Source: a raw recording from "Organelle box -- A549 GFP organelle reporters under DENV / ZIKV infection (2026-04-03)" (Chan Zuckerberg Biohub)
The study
Live human A549 lung adenocarcinoma cells, each well carrying one GFP-tagged organelle marker, were imaged in 3D every 6 h on a spinning-disk confocal, either uninfected (two replicate wells) or infected with dengue or Zika virus.

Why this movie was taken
It is one field of an uninfected control well (A4), one of 17 uninfected fields with this marker, kept for comparison with the infected wells (8 dengue, 9 Zika fields). Left panel: GFP-tagged RPL36, a marker for ribosomes, as a maximum projection that may not span the cells' whole depth, reduced in size and shown with gamma 0.7; the brightest parts can saturate. Right panel: label-free phase of the same field, one plane, reconstructed from brightfield. No channel reports infection, and the predicted nucleus and membrane channels are not shown. Scale 0.352 µm per pixel. There are only 4 frames, at 0, 6, 12 and 18 h after the first, so cells can move, divide or detach unseen between frames. Contrast is fixed across movies; bleaching, drift and focus are uncorrected. Fields of one well may overlap. The field was not chosen for what it shows and may be uneventful.

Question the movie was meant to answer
Without virus, how do the RPL36 signal and the cells' number, shape and arrangement compare between frames over 18 h, if they change at all?

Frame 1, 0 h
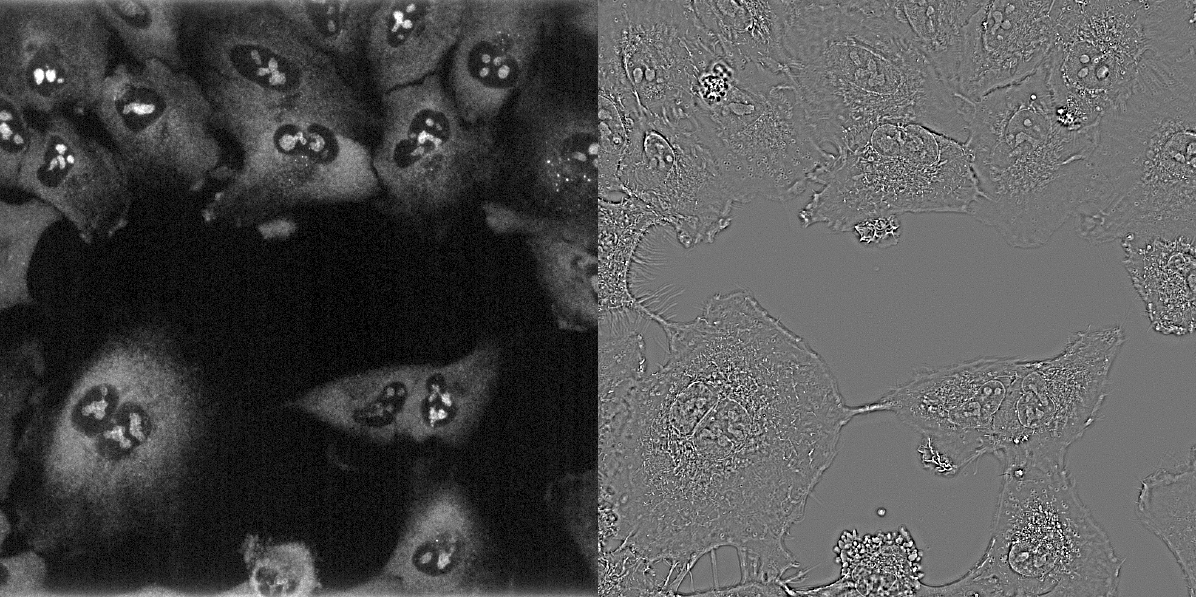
These are A549 lung epithelial cells making ribosomes, and GFP-RPL36 follows one protein of the large (60S) subunit. From other work, RPL36 is made in the cytoplasm, imported into the nucleus, built into pre-60S particles in the nucleolus, and exported to join translating ribosomes. Dengue and Zika depend on host 60S assembly (PMC10128003), so this uninfected well shows how the ribosome pool and the cells behave over 18 h without virus.

The cells look to be in a steady biosynthetic state: RPL36 is concentrated in several irregular nucleoli per nucleus, scarce in the surrounding nucleoplasm, and spread through the cytoplasm, as expected if export keeps pace with assembly. Levels differ between cells, through expression or cell thickness. One cell at the field's edge also holds bright cytoplasmic puncta, possibly lysosomal or autofluorescent.

The culture is subconfluent, with about a quarter of the field open. A crowded sheet borders the open substrate, where a very broad, flat cell has two closely apposed nuclei, or one deeply lobed nucleus, and touches a smaller neighbouring pair through a thin process. One cell cut by the field's edge has a concave margin trailing fine retraction fibres, and the part in view shows evenly diffuse RPL36 and no nucleolus; it may be entering mitosis, unless its nucleus lies outside the field. A rounded, blebbing cell at the lower border still has a nucleus with RPL36-rich nucleoli, so it is not in mid-mitosis; it could be just out of division, loosely attached or dying.

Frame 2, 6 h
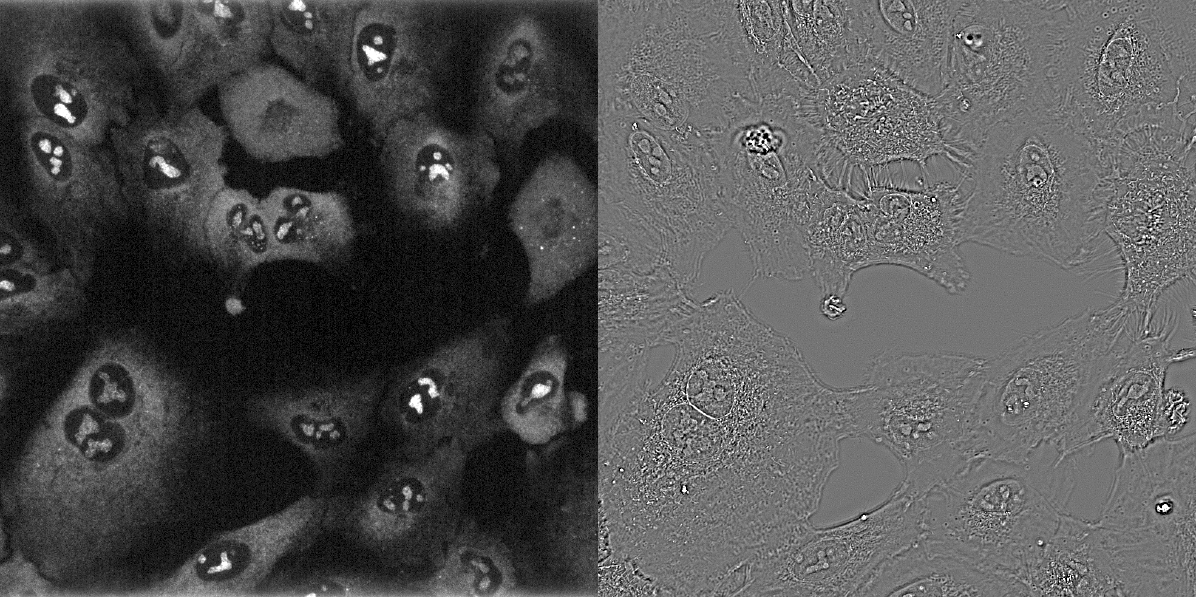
The sheet has moved into the open substrate, leaving under a tenth of the field bare, and cells are dividing. In one cell of the upper group and one at the field's edge, RPL36 no longer marks nucleoli, so both have probably entered mitosis. Signal fills the cell around a slightly dimmer centre, and phase shows granular texture, no clear nuclear outline, and fibres along the margins. In mitosis, rRNA synthesis stops, nucleoli disassemble and the nuclear envelope opens, so ribosomes mix through the cell but stay off the chromosomes; adhesions also shrink, leaving retraction fibres (PMC9106588). A projection missing the nucleus could mimic the RPL36 pattern. The edge cell carries puncta, so it may be the punctate cell seen earlier.

Another division has probably finished. At the front of the upper group, where one cell held a bilobed nucleus, two lobed nuclei with RPL36 nucleoli now sit side by side in a shared patch of cytoplasm notched between them, like new sisters. Two nuclei also lie near where the fibre-trailing edge cell was.

Elsewhere nucleoli stay bright against dark nucleoplasm, so ribosome assembly probably continues. The small pair has moved from about 20 to 40 µm apart and its cytoplasm has dimmed, probably through thinning. The broad cell now clearly looks binucleate, and its thick central region has lengthened. An elongated cell lies near where the rounded one was; respreading or replacement could explain it.

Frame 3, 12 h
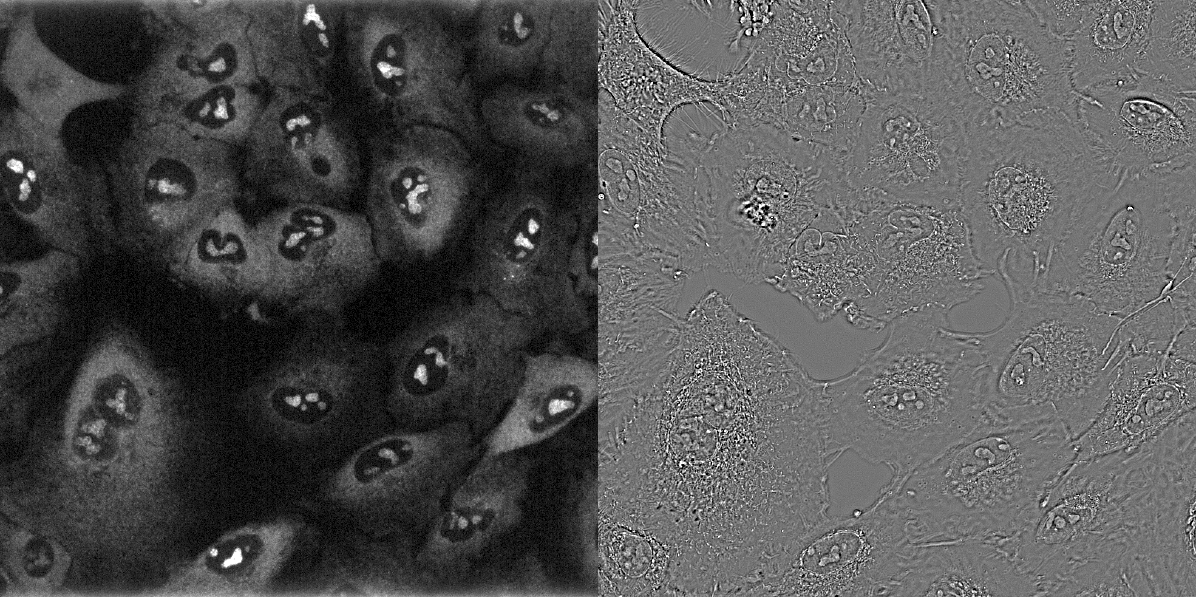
The earlier reading of mitosis gains support: neither place that held a cell without nucleoli still does. Near the field's edge, nuclei with bright RPL36 nucleoli now lie where the punctate cell was, and one has a few bright puncta beside it. This cell has probably left mitosis, restarted rRNA synthesis and rebuilt its nucleoli; the nucleus at the border could be its sister. In the upper group, the nearest nucleus is lobed, with a separate round, RPL36-poor body about 6 µm across, perhaps a micronucleus from faulty segregation, or a vacuole; two other close nuclei nearby could equally be the daughters. The six-hour gap hides the divisions, so lineage is uncertain.

The probable sisters at the front of the upper group have moved apart, each with one lobed nucleus and bright nucleoli, which supports a completed division.

Another cell, at the upper corner, now lacks nucleoli and shows diffuse RPL36, concave margins and fibres along its edge, so it has probably entered mitosis.

The sheet has spread further, nearly closing the central gap. The small pair has separated slightly more. The broad cell remains binucleate. Its thick, RPL36-bearing centre has narrowed, while phase still shows a thin sheet of cytoplasm around it and RPL36 beside the nuclei is no brighter, so the cell has changed shape rather than gathered ribosomes.

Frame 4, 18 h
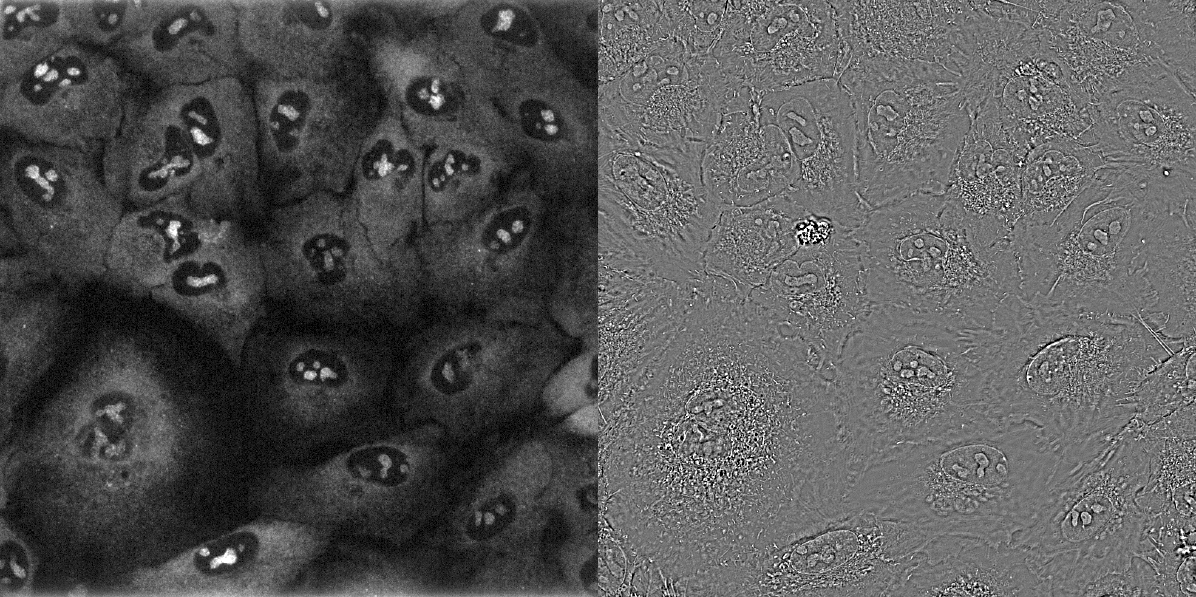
The A549 cells have closed the sheet: the open spaces are gone in phase, and the upper cells meet along continuous, polygonal borders. Spreading, migration and probably division filled them without any shift of RPL36 out of nucleoli across the population, so ribosome assembly probably continues as cells crowd.

No cell clearly lacks nucleoli now. At the upper corner, nuclei with bright RPL36 nucleoli replace the diffuse cell, supporting mitotic exit with nucleolar rebuilding, though immigration is possible. Two adjacent nuclei separated by a border lie near where one brighter cell sat, perhaps new sisters. The possible micronucleus is no longer identifiable, so that reading remains unconfirmed.

One cell of the former small pair has lost much of its nucleolar RPL36 since 12 h, to under half, while its nucleoplasm stays dark and its partner's nucleoli stay bright. Reduced assembly could explain this, but so could the nucleus lying partly outside the projected depth.

The broad cell's thick centre has become compact and rounder again, close to its area at the start, with granules around its paired nuclei. Its nuclear outlines look blurred, but its nucleoli are about as bright as at 12 h. In the upper group, the dense granular clump stays beside the same nucleus, as in every earlier frame, and still carries weak RPL36-channel signal; it is probably cell debris, attached or engulfed.

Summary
A549 cells build large ribosomal subunits in nucleoli and export them to the cytoplasm. RPL36 marks both pools, though it shows abundance, not assembly rate or translation. At 0 h, most cells held bright nucleoli, dark nucleoplasm and diffuse cytoplasmic signal, in a subconfluent culture with a wide open space. By 6 h, the sheet had advanced and the small pair had spread apart. One cell at the front of the upper group had probably divided, leaving paired lobed nuclei, and two others had lost nucleolar RPL36 and filled with diffuse signal around a dimmer centre, probably in mitosis. By 12 h, both of those places held only nuclei with nucleoli, while another cell, at the upper corner, looked diffuse. By 18 h, that corner held nuclei with nucleoli too, and the cells had closed the sheet. Across the population, ribosome distribution stayed stable while spreading, migration and probably division filled the substrate. The broad cell, probably binucleate, lengthened and then became compact again with its RPL36 pattern little changed. One cell of the small pair was the exception: its nucleoli dimmed to under half between 12 and 18 h.

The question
Partly answered. In all four frames, most cells keep RPL36 in nucleoli and cytoplasm with dark nucleoplasm, so there is no population-wide relocalisation. Diffuse, nucleolus-free cells appear at 6 and 12 h, possibly also one cut by the edge at 0 h, and nuclei with nucleoli lie in their places one frame later. Visible nuclei rise from roughly 20 at 0 h to about 24, 25 and 29, by eye and including edge cells and the diffuse cells. Comparing 0 with 18 h shows the clearest change: open substrate falls from about 24% of the field to 9%, then 2 to 3%, then none, and spread cells become a continuous sheet with polygonal borders. Division cannot be separated from immigration in the counts. Small intensity changes are uninterpretable, given bleaching, focus, projection depth and cell thickness. One field cannot define the uninfected norm.

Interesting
1. Cells reading as mitotic stay broad instead of rounding fully, with concave margins and fibres. They may divide while still well attached, or be caught early in rounding. Two other uninfected fields show the same look, and in one such cell the dim centre is bar-shaped, like a metaphase plate, with paired lobed nuclei there 6 h later. Confidence is fairly good that this is mitosis, lower for its stage. Test with a DNA dye, phospho-histone H3 and imaging every 5 minutes.

2. Nucleolar RPL36 diverges between the two cells of the small pair: one brightens from 0 to 12 h and stays bright, while the other peaks at 6 h and is dim by 18 h. Reduced ribosome assembly in one cell is a guess; a nucleus partly outside the projected depth could mimic it. Test with full-depth stacks and EU labelling of nascent RNA.

3. A dense granular clump stays beside what is probably the same nucleus of the upper group throughout, with weak RPL36-channel signal in every frame. The cell may have engulfed dead-cell debris. Confidence is low: it may only be attached or autofluorescent. Test with a pH-sensitive dye on dead cells, LAMP1 and untagged controls.

